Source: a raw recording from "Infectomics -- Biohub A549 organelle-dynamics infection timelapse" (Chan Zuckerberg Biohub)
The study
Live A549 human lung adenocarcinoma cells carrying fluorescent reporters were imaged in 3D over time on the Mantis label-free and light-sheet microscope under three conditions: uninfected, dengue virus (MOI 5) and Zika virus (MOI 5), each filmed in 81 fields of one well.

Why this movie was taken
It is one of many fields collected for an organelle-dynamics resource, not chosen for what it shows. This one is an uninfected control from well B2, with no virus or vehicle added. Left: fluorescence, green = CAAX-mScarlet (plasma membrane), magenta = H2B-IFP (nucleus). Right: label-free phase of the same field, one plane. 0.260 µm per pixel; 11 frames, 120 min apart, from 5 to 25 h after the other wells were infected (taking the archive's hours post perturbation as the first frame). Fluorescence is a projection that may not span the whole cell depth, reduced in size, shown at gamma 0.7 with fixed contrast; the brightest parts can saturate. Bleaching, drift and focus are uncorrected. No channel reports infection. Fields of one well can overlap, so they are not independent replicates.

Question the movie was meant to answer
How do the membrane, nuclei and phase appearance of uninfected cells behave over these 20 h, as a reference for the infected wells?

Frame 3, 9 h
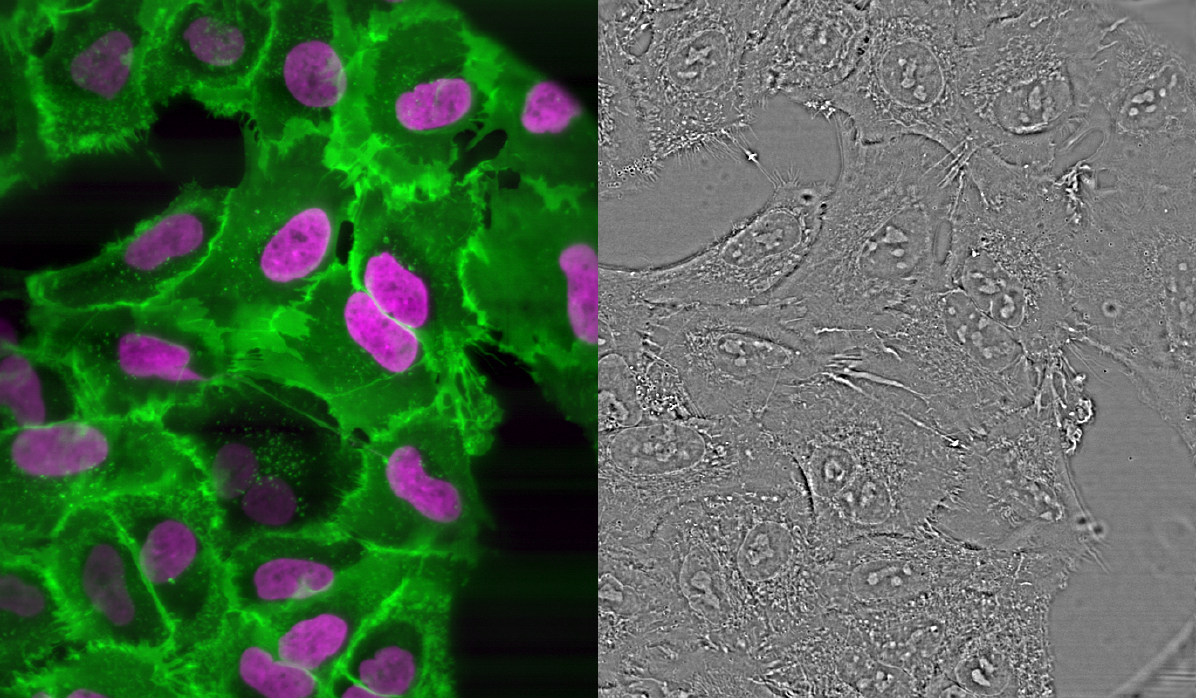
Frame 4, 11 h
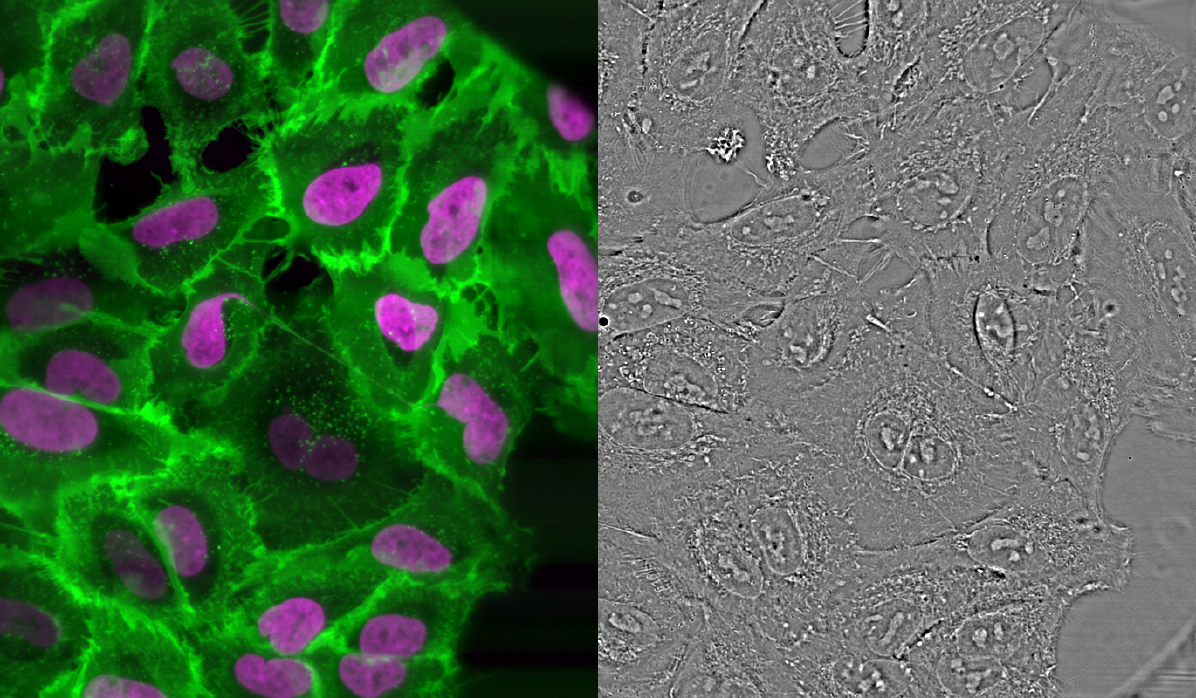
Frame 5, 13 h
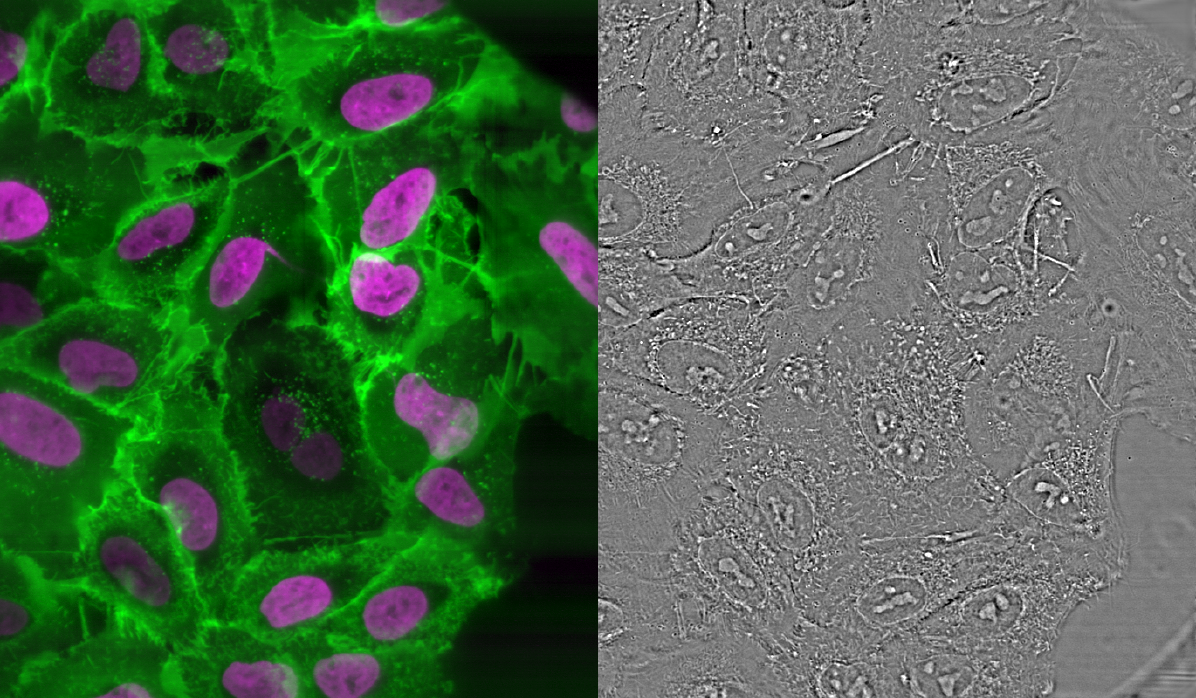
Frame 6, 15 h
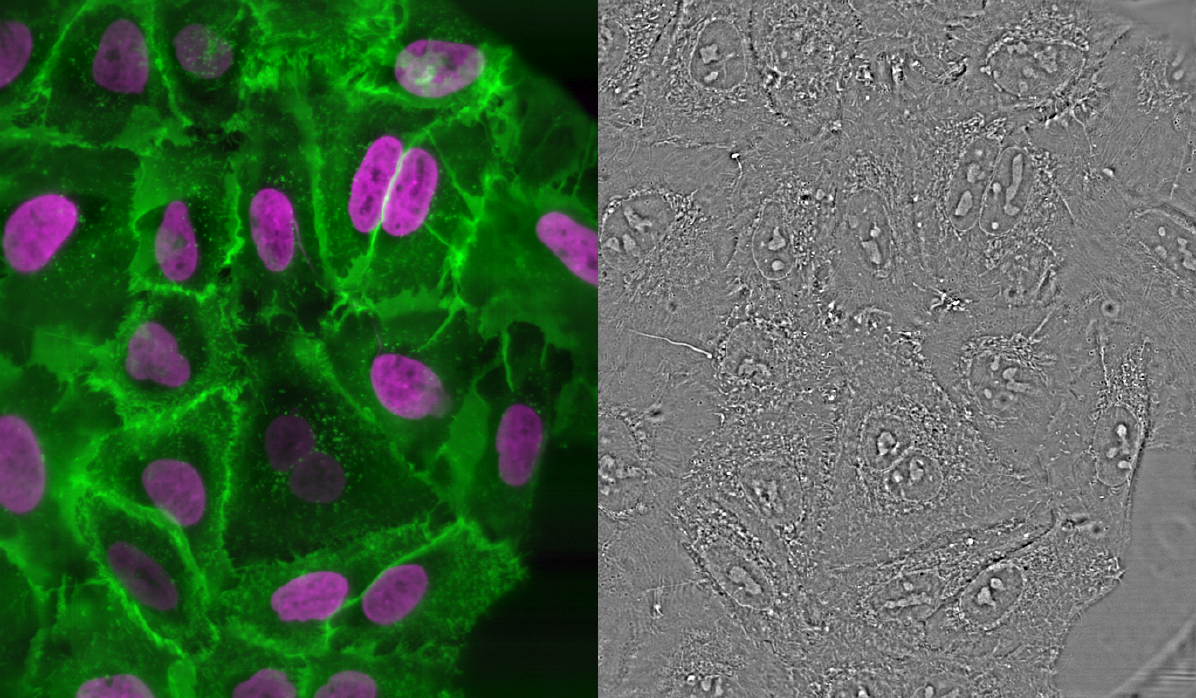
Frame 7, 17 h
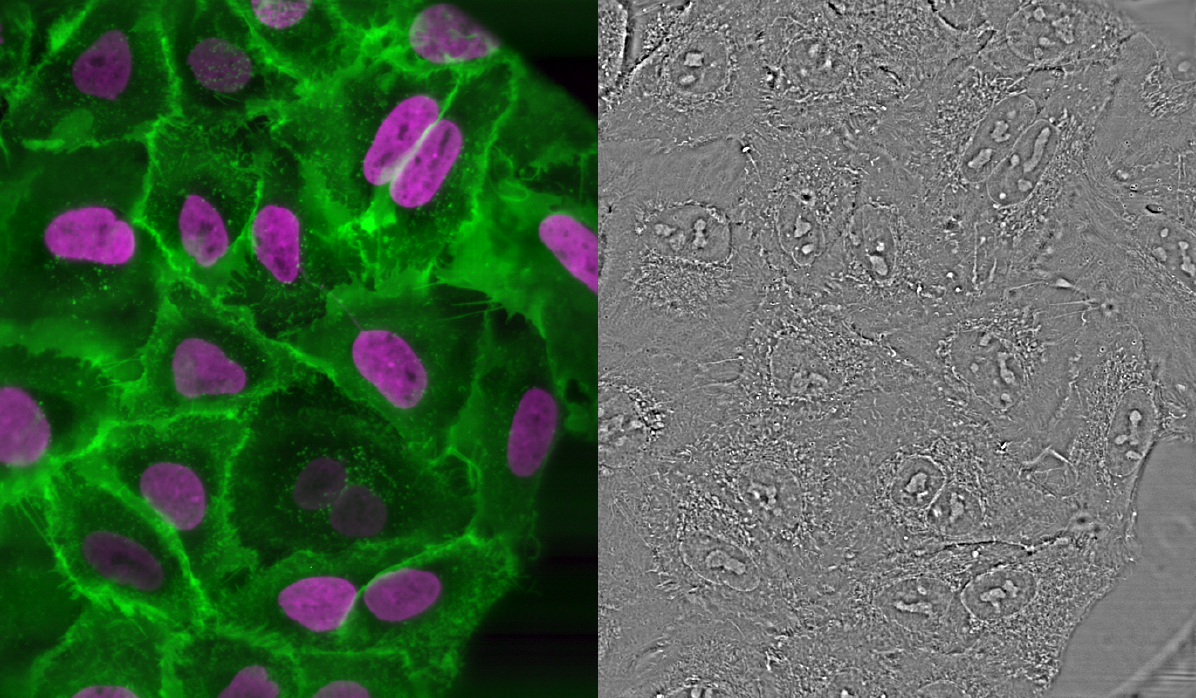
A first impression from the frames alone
A beaded chromatin thread joins two interphase nuclei for 16 h, through one relaxation and re-extension. Seen: an H2B thread with one persistent bead lies between the same two nuclei from 9 h to 25 h. The nuclei go from about 77 µm apart to about 40 µm and back to about 75 µm. The thread is nearly unbroken at 11 and 17 h. Its middle is undetected at 13 h and can be followed again by 15 h. Known: in other cell lines chromatin bridges typically last about 10 h and break under actomyosin-driven stretching (PMC7347108). Inference: this bridge survives repeated stretching in motile epithelial cells, so the cells may move within its slack or pay chromatin out of the nuclei. Breakage with recoil during the faint intervals is not fully excluded.

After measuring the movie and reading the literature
DNA thread between two nuclei shortens, then lengthens
In one pair of uninfected lung cancer cells, a thin DNA-bearing thread lies between two nuclei in 9 of 9 frames over 16 hours while they move from 77 to 41 µm apart and back to 75 µm, but its middle cannot be seen at 13 and 25 hours, so it is probably, not certainly, unbroken.

When a cell divides with chromosomes still joined, the daughters can stay linked by a thread of chromatin. One pair of uninfected A549 nuclei in this movie shows such a thread.

The weak point comes first. At 13 h no H2B signal can be found across a 13 µm chord between the two fragments, although the same test finds the thread clearly at 9 and 11 h. The nuclei were closer then than at 11 h, so stretching of the whole thread does not explain the loss. A gap at 25 h also fails. The movie is a projection that may not span the cell depth, reduced in size and with 2 h between frames, so it could hide an intact segment, or make two separate tails look joined. It is unlikely to create the thread itself.

What is seen: H2B fragments extend from both nuclei in 9 of 9 frames from 9 to 25 h. The signal is gapless in 2 of 9 (11, 17 h), and the gaps at 15, 19 and 23 h hold signal above all 20 controls. The traced path beats random paths in 9 of 9 frames. The nuclei go from 77 to 41 to 75 µm apart while the path goes from 55-62 to 22 to 55 µm. It does not track the membrane signal along its length, though a membrane ridge partly follows it at 11 h.

The division was not filmed. Two nuclei overlap here at 5 h and one has a tail at 7 h, so they are probably sisters.

I favour a bridge that stayed intact to 23 h (about 75%), because it is whole at 17 h and then lengthens in line. A break by 13 h (about 20%) has support: the empty gap, a bead at the fragment tip, and a right fragment about 4 µm shorter than at 11 h.

The first reader suggested slack or pay-out. At 17 h the thread is straight, so slack is disfavoured there. From 9 to 17 h the bead nears the left nucleus (56 to 16 µm between centres) but not the right (21 to 27 µm). This assumes one bead throughout, and it is faint before 15 h. Whether chromatin is reeled in or recompacts is untested.

The nearest paper, PMC7347108, reports a median lifetime near 10 h, but long survival where cells move little and bridges stay short. A bridge peaking near 62 µm fits that by analogy. What is left as new is one shorten-and-lengthen cycle in one pair. No long thread appears in 0 of 5 other movies beyond a short post-mitotic neck in one, so no rate can be stated. The record has no paper.

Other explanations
1. Broke by 13 h; the tails later lay end to end or overlapped. For: gap signal at control level; bead at the fragment tip; bead to right nuclear edge falls from 12.3 to 8.4 µm, compatible with modest recoil. Against: bead to right centroid is unchanged (22.4, 21.6 µm); gapless at 17 h; gap signal at 15, 19, 23 h; lengthens in line. About 20%.
2. Broke at 23-25 h. For: one 25 h gap is undetected. Against: both ends stay long and in line. About 15% if it survived 13 h.
3. Two nuclei that are not sisters. For: division not filmed, tail gap at 7 h. Against: overlapping nuclei at 5 h. About 5%.
4. Bleed-through of a membrane fibre. For: a CAAX ridge partly follows the thread at 11 h; CAAX is above its flanks on 72-77% of the path at 9-13 h. Against: along-path correlation -0.45 to 0.09. About 1%. The ridge may be a membrane canal around the bridge (inference).
5. Cause of shortening: reeling into the left nucleus or tail, versus elastic recoil or recompaction. Untested; integrated thread signal was too noisy.

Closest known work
PMC7347108 (opened, passages) is nearest. Same: interphase bridges, lifetime about 10 h median, taut segments stretching beside retracting slack ones, extension needed for breakage, long survival in less motile lines, loss of histone signal on stretching. Differs: induced bridges, GFP-BAF; A549 not found in its text by keyword (its supplement, naming the lines, was not available). Left as possibly new: one spontaneous A549 bridge shortening and re-lengthening; that cycle was not in the passages read.
PMC12528419 (opened): nuclei with intact bridges are under tension. Differs: cytokinesis, HeLa and BE cells.
PMC8505897 (opened): some bridges persist to interphase; gaps seen in mitotic bridges are often real breaks, which counts against treating gaps as dimming. Differs: RPE1/MCF10A, mainly mitosis.
PMC10322708 (opened): later consequences of bridges.
PMC12940321, PMC10131833, PMC11446916: abstracts only.

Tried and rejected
Bleed-through. Chance linking of noise by the tracer (random paths). Slack at 17 h. Integrated thread intensity as a test of pay-out against recoil: too scattered, not used. Automated bead picking chose a tail bend at 21 and 23 h; the bead was re-measured. My earlier account of the 13 h gap as histone loss on overall stretching: weakened, since the nuclei were closer than at 11 h. My earlier statement of no recoil: withdrawn, as the right fragment shortens by about 4 µm.

